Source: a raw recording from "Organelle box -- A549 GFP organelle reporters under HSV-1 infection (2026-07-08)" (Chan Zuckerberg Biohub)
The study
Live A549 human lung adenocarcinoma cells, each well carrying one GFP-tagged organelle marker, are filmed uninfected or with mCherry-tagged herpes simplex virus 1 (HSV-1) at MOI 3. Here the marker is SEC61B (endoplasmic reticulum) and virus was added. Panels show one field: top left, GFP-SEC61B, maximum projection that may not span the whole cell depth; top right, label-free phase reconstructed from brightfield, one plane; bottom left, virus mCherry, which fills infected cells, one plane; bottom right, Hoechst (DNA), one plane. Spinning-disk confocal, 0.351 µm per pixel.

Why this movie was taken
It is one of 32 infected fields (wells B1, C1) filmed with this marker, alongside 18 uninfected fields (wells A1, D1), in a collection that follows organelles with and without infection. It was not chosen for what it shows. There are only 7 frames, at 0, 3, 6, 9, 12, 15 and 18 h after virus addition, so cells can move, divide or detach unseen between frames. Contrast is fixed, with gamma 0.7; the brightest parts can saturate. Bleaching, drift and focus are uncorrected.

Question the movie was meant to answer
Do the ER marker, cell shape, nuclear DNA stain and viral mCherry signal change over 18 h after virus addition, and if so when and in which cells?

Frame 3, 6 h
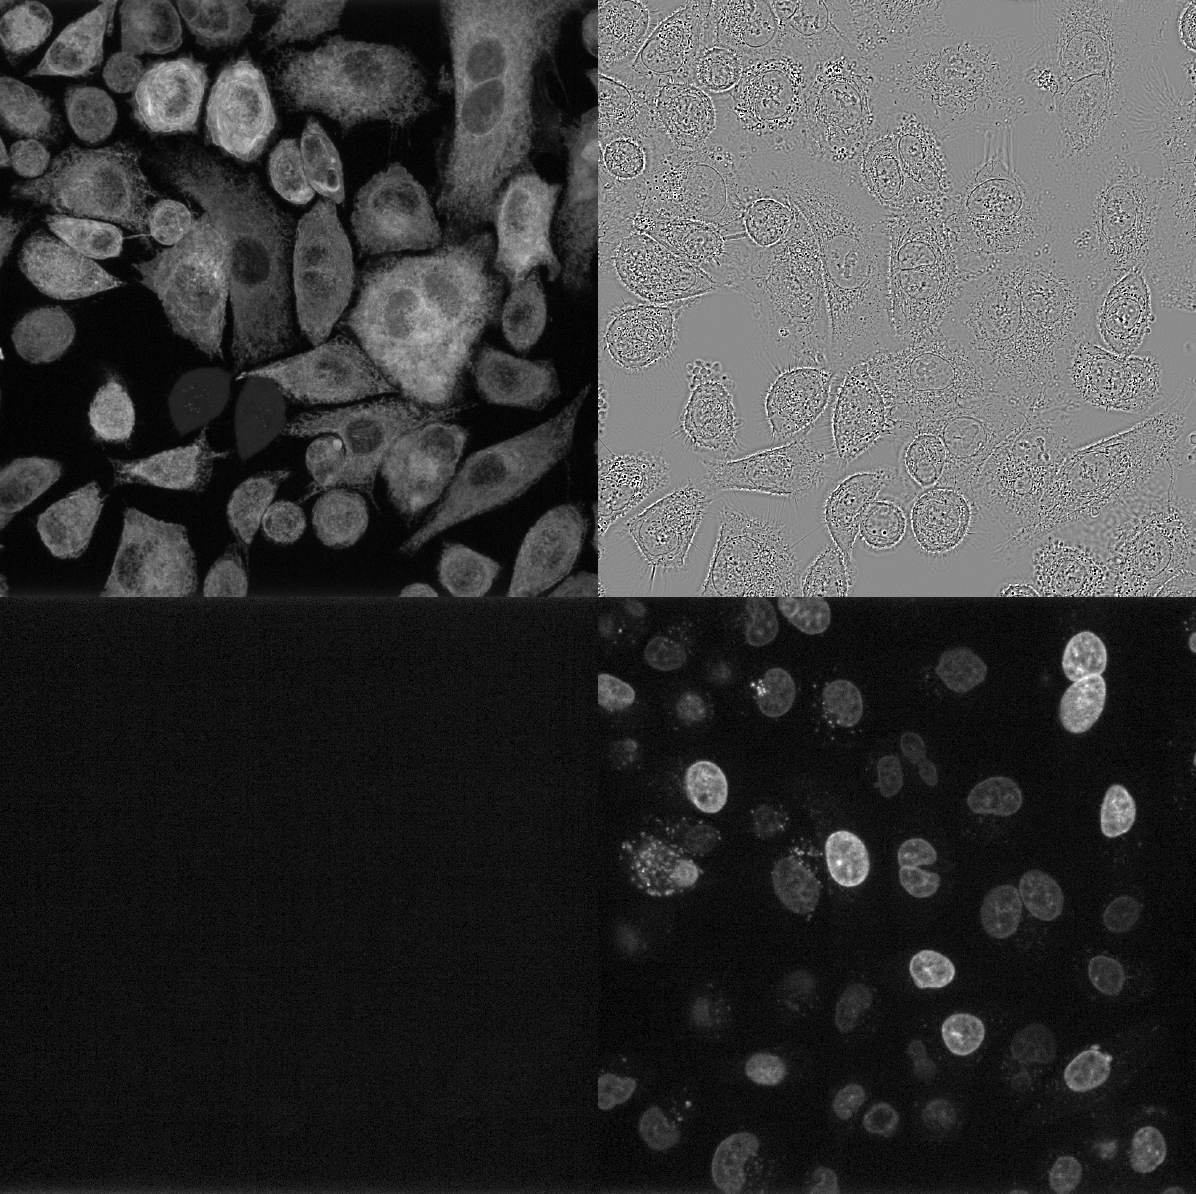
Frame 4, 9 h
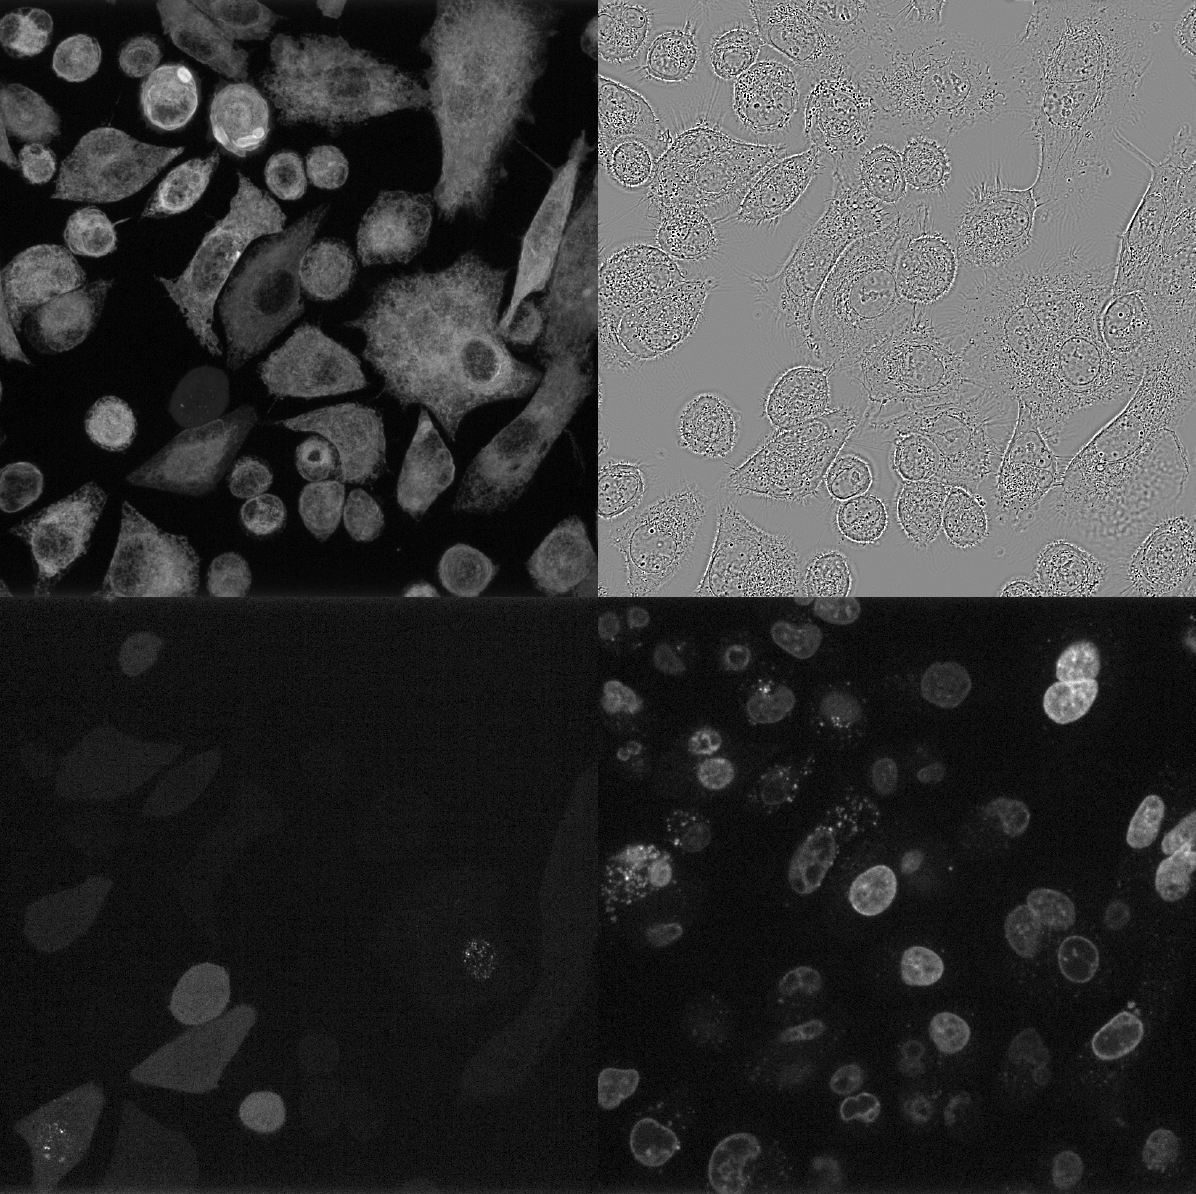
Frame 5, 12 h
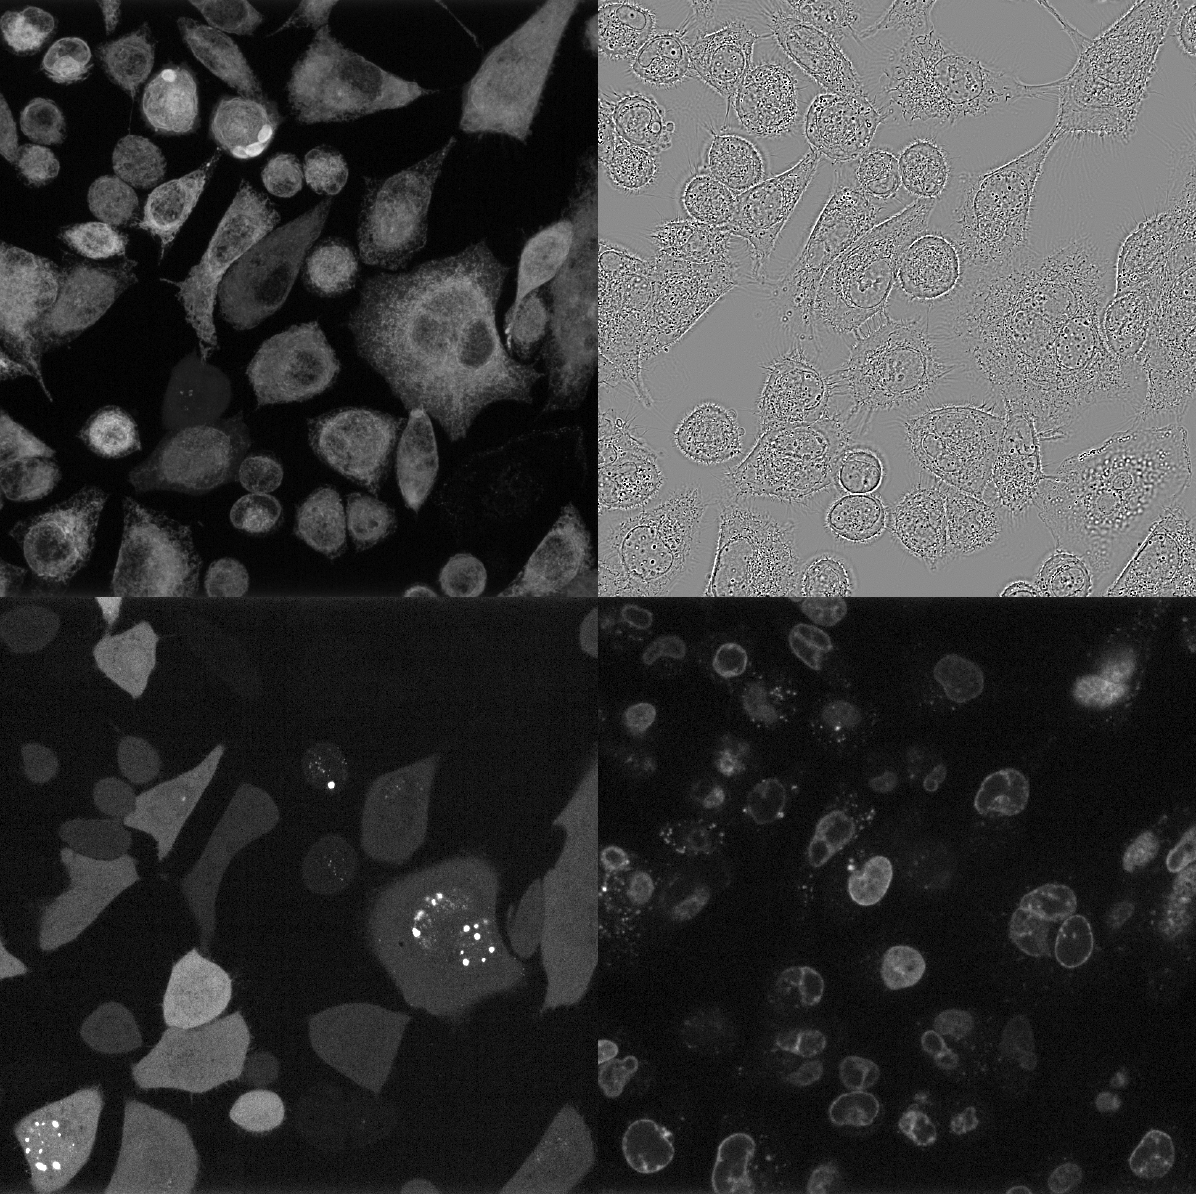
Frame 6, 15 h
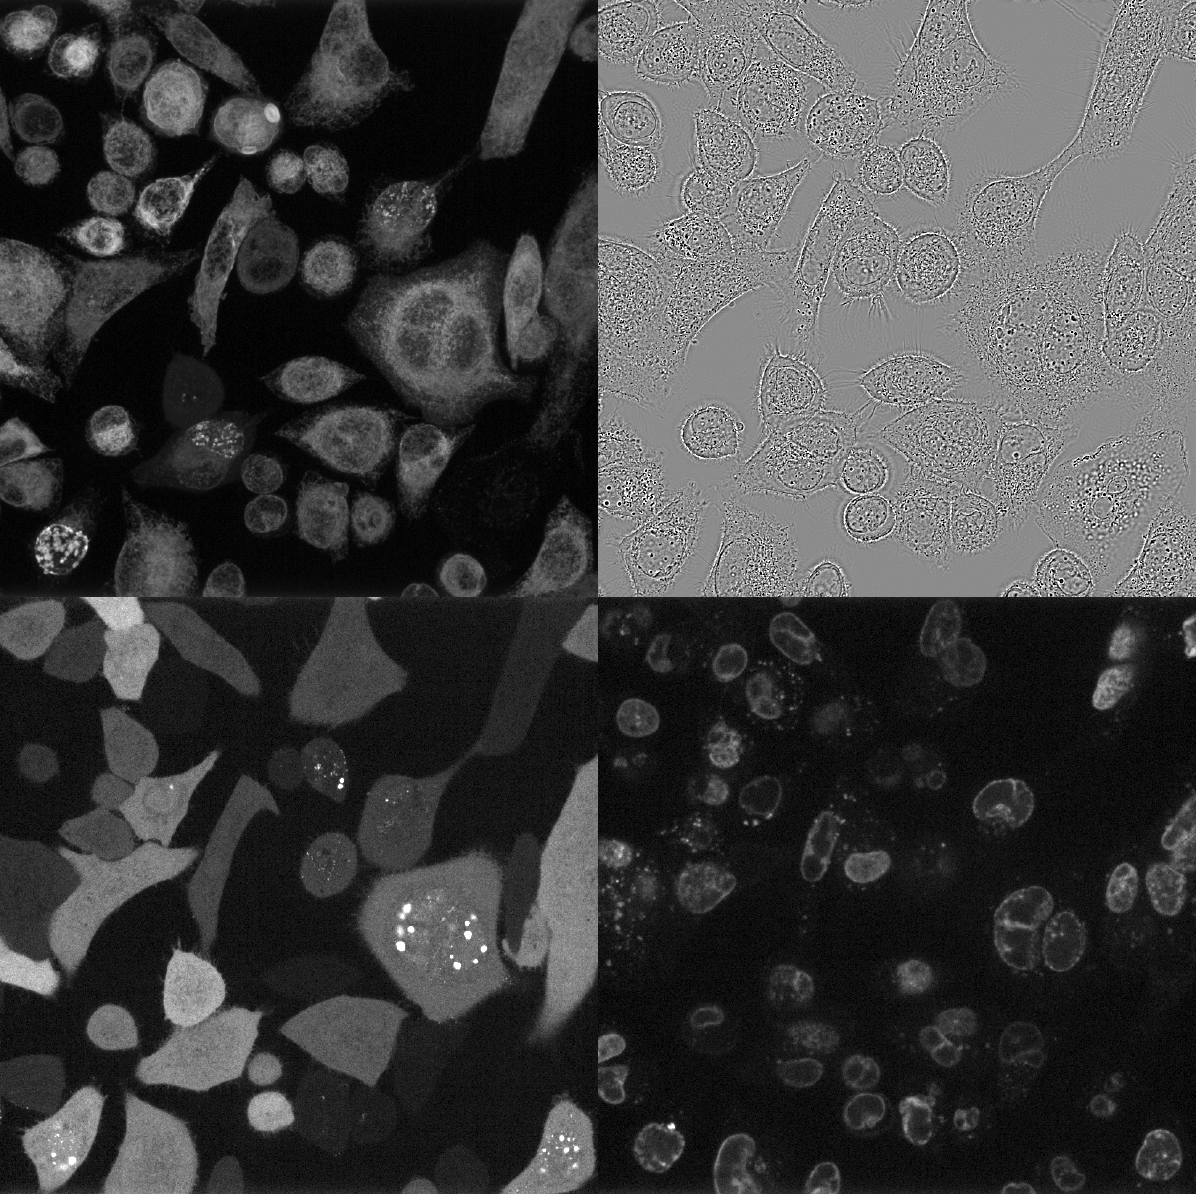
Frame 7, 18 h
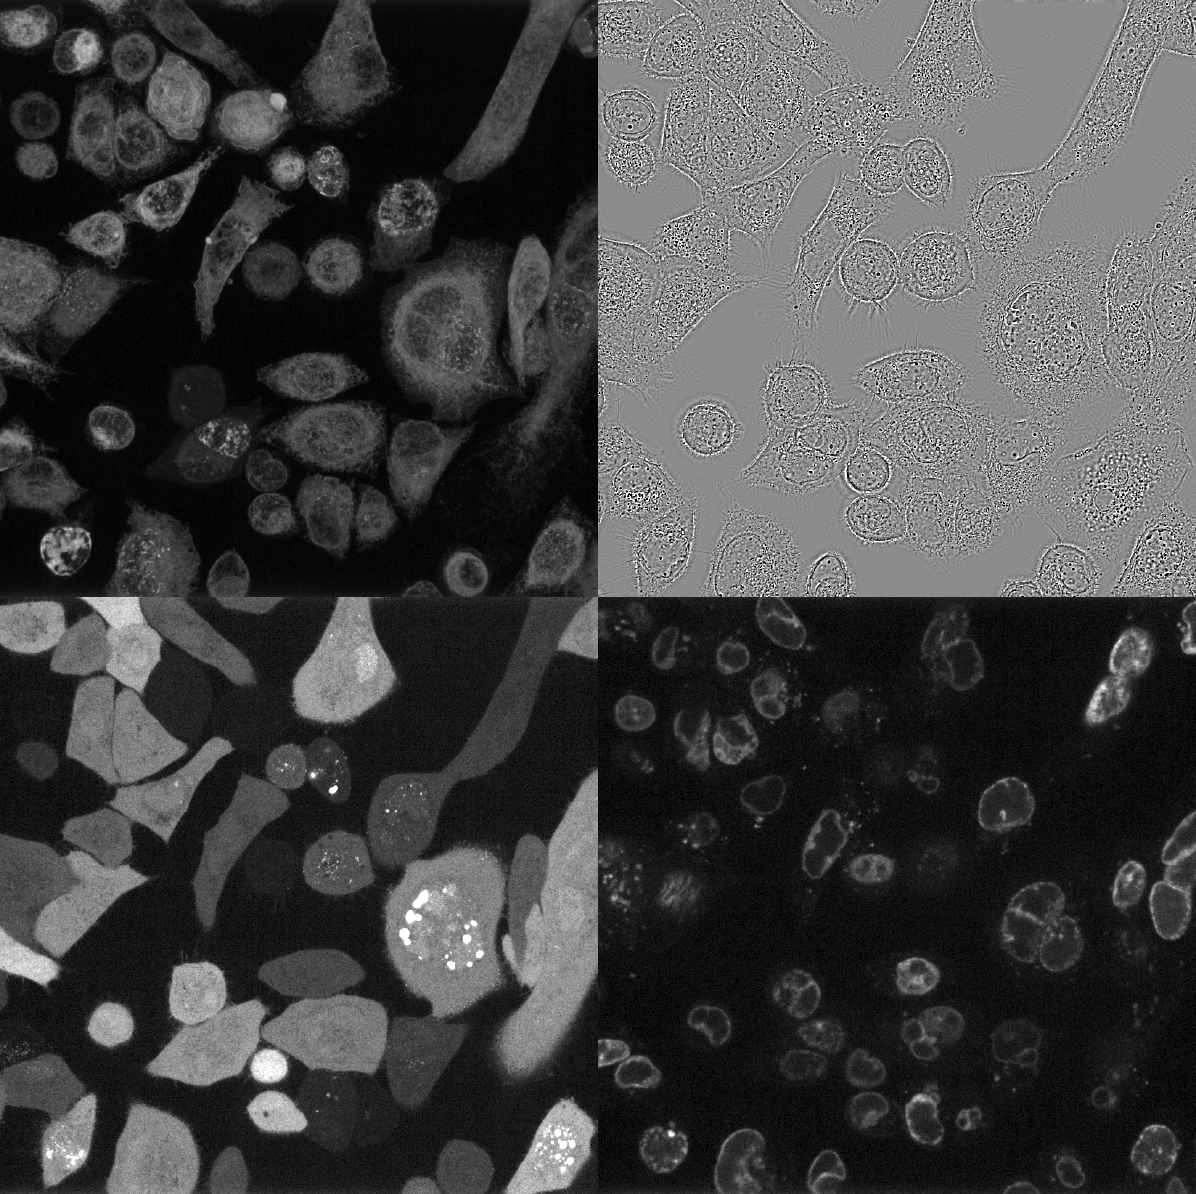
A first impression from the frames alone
SEC61B gathers into nuclear bodies late in infection, then coarsens into patches or a mesh. Seen: discrete SEC61B bodies appear over nuclei at 15 h, hours after mCherry. By 18 h they are larger in the edge cell, mesh-like in the cell above the multinucleate cell, and similar in the angular cell. The edge cell also loses most peripheral ER signal. All affected cells are mCherry-positive, and the uninfected fields described in the notes lack these bodies. Known: HSV-1 remodels nuclear membranes, and virions can pile up in inner-membrane invaginations when release is impaired. Inference: an ER membrane protein is drawn into nuclear-membrane infoldings or stacked perinuclear ER as a late stage. The projection cannot separate bodies inside the nucleus from bodies above or below it.

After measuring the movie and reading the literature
Herpes infection packs an ER protein over nuclei
Fifteen to eighteen hours after herpes simplex virus was added, a minority of lung cancer cells (13 of 44 nuclei scored without knowing the treatment, against 0 of 28 uninfected) had a tagged endoplasmic reticulum protein in bright clumps or meshes over the nucleus; whether these lie inside the nucleus is not known.

The deciding test, whether these bodies lie inside the nucleus or on it, could not be run: the GFP image is a projection, and no z-stack, lamin stain or second ER marker is available. What follows establishes the appearance, not the mechanism.

SEC61B normally marks a fine ER net with a darker nucleus. In this field that holds until 9-12 h after HSV-1 is added. At 15 h some cells show bright bodies over the nucleus, which by 18 h are coarser patches or a mesh. The first reader described the main cells correctly.

The appearance repeats in all three other infected movies opened, covering both infected wells. Scored blind, 13 of 44 infected nuclei at 18 h had clear bodies and 0 of 28 uninfected nuclei did. An automatic score agreed in direction, 28/125 against 1/88, but it missed 5 blind positives and flagged 4 blind negatives. Most infected nuclei do not show bodies at 18 h.

In 9 of 12 cells measured the bodies stop near the nuclear outline; one cell clearly breaks the rule. The nuclear-to-perinuclear GFP ratio is 2.79 in clear cells against 1.23 in other infected cells, though cells were chosen on GFP. The loss of surrounding ER is not specific: it falls in infected cells generally, and in the edge cell mostly before the bodies form. In one of eight tracked cells nuclear signal fell too.

The first reader's statement that every affected cell is mCherry-positive is wrong. Three cells in B_1_5 have bodies with mCherry at or near background but rim-like DNA staining, as in infected cells.

My best guess is remodelled membrane of, or attached to, the nuclear envelope. ER condensed on the nuclear surface is a strong rival, because HSV-1 is described as condensing ER around the nuclear rim. Bodies avoided viral mCherry foci more than rotated controls in only 4 of 9 cell-frames, and had no consistent relation to Hoechst. Trapped virions are untested. The projection cannot create the infected-uninfected difference by itself, since both were projected alike, but it could make surface clumps look nuclear, and merging in projection could mimic a mesh. Changes in cell height could add to it.

No paper accompanies the data. The nearest opened result is KSHV, where VAPA forms puncta and tubules inside nuclei. For HSV-1, VAPB rises at the rim while calnexin does not. A paper on HSV-1 UL34 and ER architecture could not be opened. What remains new is SEC61B in these bodies in live HSV-1-infected A549 cells, with their timing. The archive's full GFP stacks could settle inside versus on top.

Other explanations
1. ER condensed or vesiculated on the nuclear surface, seen in projection (about 30%). For: HSV-1 is described as condensing the ER around the nuclear rim (citing work I could not open); general ring loss; the projection stacks upper and lower surfaces. Against: bodies are discrete and confined to the nuclear outline in 9 of 12, also in spread cells. 
2. Late nuclear-envelope rupture or dying cells (about 10%). For: late, small round cells among those affected. Against: cells stay attached with sharp Hoechst rims; mCherry retained where present. 
3. Tag effect or released GFP fragment aggregating (about 8%). For: one reporter. Against: 0/28 uninfected nuclei, including bright cells. 
4. Bleed-through, saturation, duplicate frames, focus (about 2%). Against: bodies in three cells at or near mCherry background; frames distinct, low saturation.

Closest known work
Nearest opened: PMC12548478 (passages), KSHV: nucleoplasmic reticulum expands and ER-resident VAPA forms bright puncta and tubules through the nucleus. Same: ER membrane protein, nuclear puncta, lytic herpesvirus infection. Differs: gammaherpesvirus, 72-96 h, fixed, VAPA, with lamin and EM. 
PMC6406291 (passages), HSV-1 HeLa: VAPB NE:ER ratio rises 1.18 to 1.80 at 16 h, calnexin ratio unchanged. Same virus and time. Differs: rim change, not bodies; calnexin contrasts with SEC61B here. 
PMC8412291 (passages), HSV-2 egress proteins in transfected cells: nuclear-envelope invaginations or extravagations. Differs: viral reporter, transfection. 
PMC6681629 (passages): folds and invaginations of nuclear membranes with HSV-1 lacking US3, by EM. Differs: mutant, no SEC61B. 
PMC9892522 (passages): HSV-1 virions in intranuclear herniations after DDX3X depletion. Differs: EM, depletion. 
PMC9262197 (passages): X-ray tomography; its introduction says ER condenses around the nuclear rim in HSV-1 infection. 
PMC6080407, PMC7948757 (passages): ER/Golgi EM; HSV-1 stage reporter. No SEC61B bodies in passages read. 
Not openable: PMC5446647, HSV-1 UL34 and global ER architecture, title known; may be the closest HSV-1 precedent. 
Abstract only: PMC4664973 (HCMV inner-membrane infoldings). 
Left as new: SEC61B bodies over nuclei in live HSV-1-infected A549 cells, with timing.

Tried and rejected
Granularity alone was too loose: it caught a cytoplasmic inclusion in C_1_2, mitotic cells and debris. Specific loss of peripheral ER in body cells: not supported against non-body infected cells (p=0.07). General exclusion from mCherry foci: rejected as a rule, 4 of 9 cell-frames. Hoechst colocalisation: no consistent sign. All affected cells mCherry-positive: rejected by three cells. Dependence on mCherry is not clean: automatic hits 27/98 at mCherry >=0.1 vs 1/27 below (p=0.008), but blind positives 11/37 vs 2/7. Later searches were refused, so absence in print is weakly tested. The stitch seam in B_1_5 does not explain bodies elsewhere.

